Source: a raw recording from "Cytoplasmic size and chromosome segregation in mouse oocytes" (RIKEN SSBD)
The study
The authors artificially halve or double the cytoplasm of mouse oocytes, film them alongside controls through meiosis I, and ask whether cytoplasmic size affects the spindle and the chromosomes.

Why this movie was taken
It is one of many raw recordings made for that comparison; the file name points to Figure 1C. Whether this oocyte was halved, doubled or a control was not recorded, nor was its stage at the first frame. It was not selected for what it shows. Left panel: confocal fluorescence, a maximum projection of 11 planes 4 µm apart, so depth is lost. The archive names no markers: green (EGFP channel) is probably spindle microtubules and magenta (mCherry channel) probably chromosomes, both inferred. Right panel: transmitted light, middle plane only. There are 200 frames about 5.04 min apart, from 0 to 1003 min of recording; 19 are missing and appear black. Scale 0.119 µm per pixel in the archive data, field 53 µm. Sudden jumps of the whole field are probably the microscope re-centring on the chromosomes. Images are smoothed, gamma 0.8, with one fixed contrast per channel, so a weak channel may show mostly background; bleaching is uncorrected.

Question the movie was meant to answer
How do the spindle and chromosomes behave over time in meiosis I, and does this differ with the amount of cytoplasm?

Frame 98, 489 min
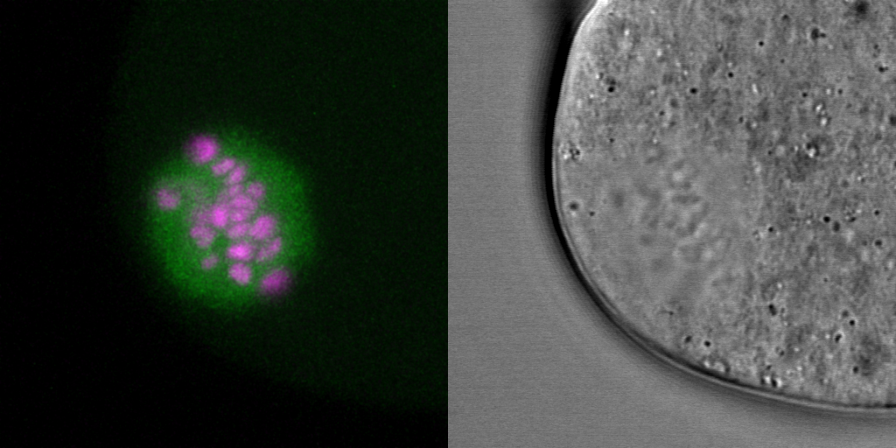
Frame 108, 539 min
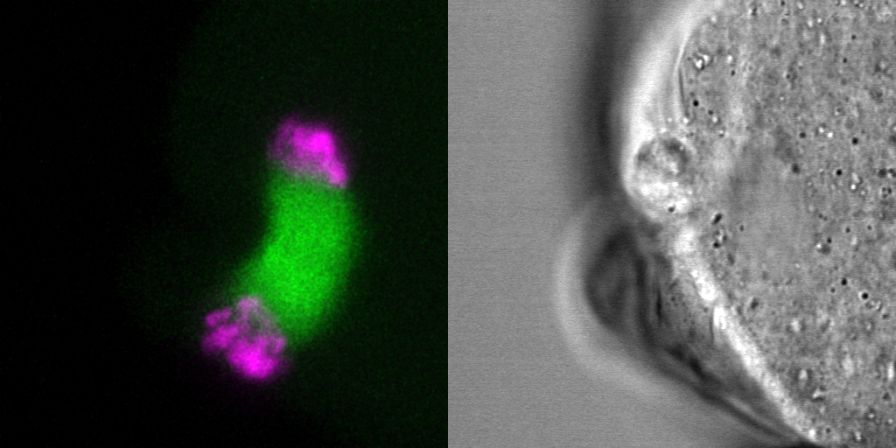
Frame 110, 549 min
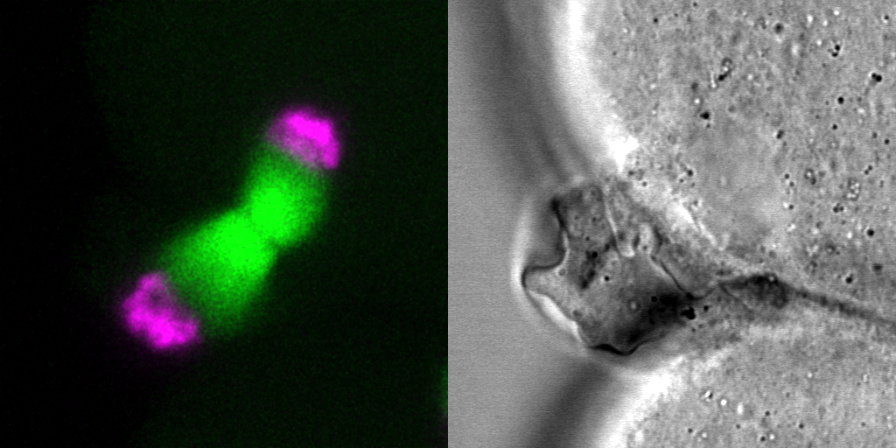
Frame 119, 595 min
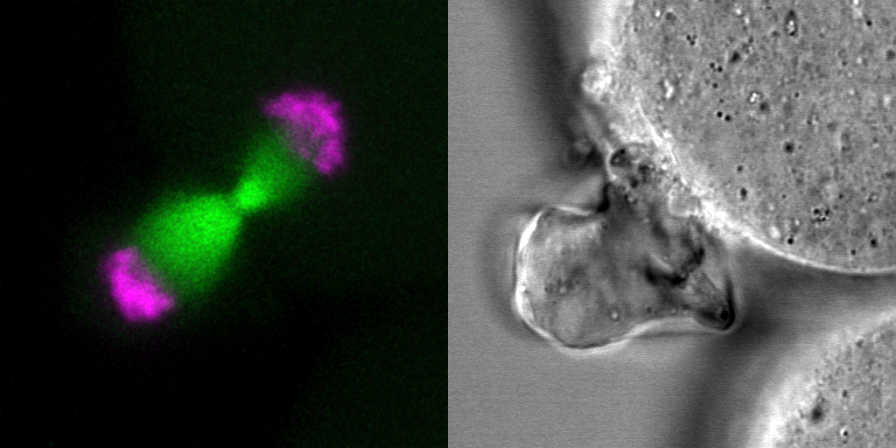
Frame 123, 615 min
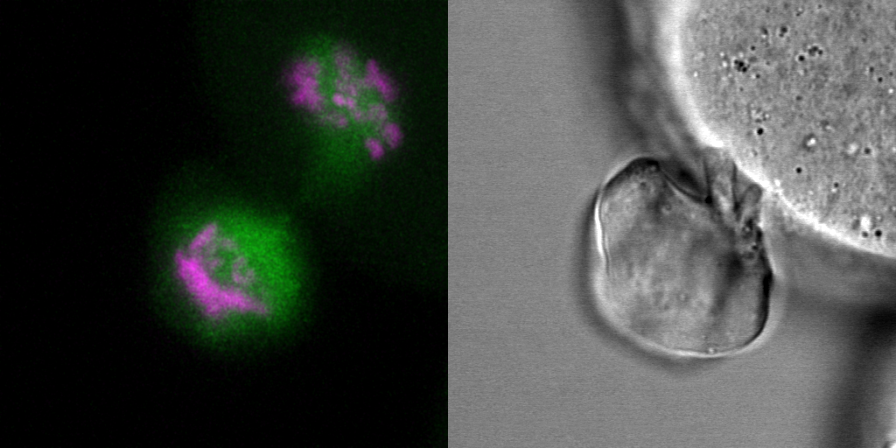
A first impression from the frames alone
Spindle starts anaphase parallel to the cortex, then swings as the furrow forms. Seen: at 519-524 min the separating sets lay nearly parallel to the cortex, about 10 µm beneath it, with a notch opposite the spindle middle. By 539 min the spindle was curved, with one set in a protrusion. By 549 min it was straight and perpendicular. Known: the textbook spindle is perpendicular before anaphase I, and a notch-then-rotate sequence is described for anaphase II in mouse [PMC8448345]. Inference: the ingressing furrow, or unequal cortical pull on the two sets, breaks the symmetry and rotates the spindle. The summary reports the same in another oocyte of the set, so it may recur.

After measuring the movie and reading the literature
Egg spindle divides sideways, then swings upright
In one of four mouse egg cells examined, the chromosomes began to separate along an axis lying flat under the cell surface, the surface dented over the middle with a bulge on either side, and within 15 to 20 minutes the spindle stood on end so that one set went into the polar body.

The cause of the turn cannot be tested here: there are no raw planes, no actin, myosin or RhoA signal, no perturbation, and sampling is 5 min with a missing frame just before the turn. What can be tested is the geometry.

A mouse oocyte discards half its chromosomes into a small polar body. In meiosis II the spindle lies flat under the surface and turns upright during anaphase; in meiosis I it is usually upright already. In this oocyte it was not. At 524 min, the first frame with two clear sets, their axis makes 2-4° with the cortical tangent and both sets lie about 10 µm deep. At 529 min it is 5°. After a missing frame it is 45-62° at 539 min and 82-89° at 544 min, with one set 17-20 µm inside and the other beyond the cell outline. The cortex is smooth at 519 min; at 524 min it carries a sharp notch opposite the midzone with a bulge on each side. The notch therefore comes before the turn. The spindle is curved at 539 min and has a waist by 549 min.

The maximum projection loses depth. The in-focus edge and notch put the nearest cortex roughly in the image plane, so a depth tilt would leave the axis tangential, but raw planes would be needed to prove it. Rolling cannot move one set outward and the other inward. The flat state was not rigid: in projection the axis was 21-27° off parallel at 509 min, though the spindle was then seen nearly end-on.

The whole sequence is seen in 1 of 4 oocytes. Projected angles rise after separation in 4 of 4, but a lasting upright end is seen in 3 of 4. L2, the only other one with a clear early notch and two bulges, reached about 50° and then fell back to 0-10° as its spindle bent under the zona. That speaks against the notch being enough to drive the turn. L21 started at 41-43°. L32 was near-parallel just before separation (1-12°), but its first anaphase frame is foreshortened and the next is missing.

The furrow-plus-cortical-pull mechanism was established in meiosis II (PMC8448345; PMC3179692). The nearest paper, PMC6168559, already reports non-perpendicular meiosis I spindles near the cortex, early furrowing, and asymmetric division when one pole anchors and protrudes, and cites an earlier 90° rotation. What is left is one oocyte in which the notch was not delayed and division was still asymmetric. The source abstract does not mention it; the full paper was not found.

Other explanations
1. Projection artefact: spindle already tilted toward the cortex in depth at 524 min. Against: the edge beside the spindle is in focus in the mid-plane with the notch opposite the midzone, so the nearest cortex normal is roughly in-plane; tilt in z then stays tangential and the 2D angle is an upper bound. The face-on look of the sets (along/across ratio 0.74 and 0.92) does suggest z tilt. Raw planes were not available. Probability 0.08.
2. Whole-oocyte rolling. The stage and cell do move. Against: angle and depth are measured against each frame's own outline; one set goes from about 10 µm inside to 7-10 µm outside while the other deepens to 17-20 µm. As main cause 0.05.
3. Anchoring of one pole with actin-driven post-anaphase migration (PMC6168559) rather than furrow ingression: not separable here, may coexist. Probability 0.4.
4. Pre-existing spindle wobble that protrusion merely captured: projected angles varied before anaphase in this movie and widely in L2. Possible contributor; 0.1.
5. Manipulation effect: zona visible in L2, not in the main movie; treatment unrecorded, untestable.

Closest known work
PMC6168559 (opened), nearest: mouse oocyte meiosis I. Same: untreated near-cortex spindles can enter anaphase I non-perpendicular (more than 10° off); mean midzone-cortex distance 7.1 µm; nearby cortex furrows about 10 min earlier; 13 such oocytes still divided asymmetrically when one pole anchored and migrated into a protrusion (Fig. 8f by its caption). It also cites an earlier report (not opened) of a parallel meiosis I spindle rotating through 90° after anaphase. Differs: in its asymmetric cases furrowing was delayed, whereas here a notch is present while the axis is parallel. It says it was unknown whether protrusion precedes spindle entry in meiosis I.
PMC8448345 (opened): meiosis II; same invagination, two protrusions, rotation, collapse of one; RhoA and Cdc42 tested.
PMC3179692 (opened): meiosis II; unilateral midzone furrow plus cap protrusion help rotate the spindle.
PMC7341875 (opened): meiosis I spindle speed; analysed only spindles that kept their orientation, so a case like this would be excluded.
LEFT AS NEW: the order notch-then-turn in one meiosis I oocyte that still divided asymmetrically.

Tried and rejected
The unconstrained circle fit for main frames 108-112 (43°, 89°, 30°, 79°) failed because a neighbour and the polar body entered the outline; replaced by main-cell contours with fixed radii. The set-based 41° at main frame 104 splits an unseparated plate and was replaced by the spindle axis, 0-4°; the same applies to L2 98, L21 82 and L32 106. Refits of L21 85-87 gave 10-89° depending on radius and are not relied on. Depth at main 106 from a check (17-18 µm) used an outline that included the bulge and was not used. At frame 111 a neighbour's chromosomes contaminated one cluster. Estimating z tilt from set shape was inconclusive because sets also compact. My earlier statement that all other oocytes simply repeat the swing was narrowed after checks.

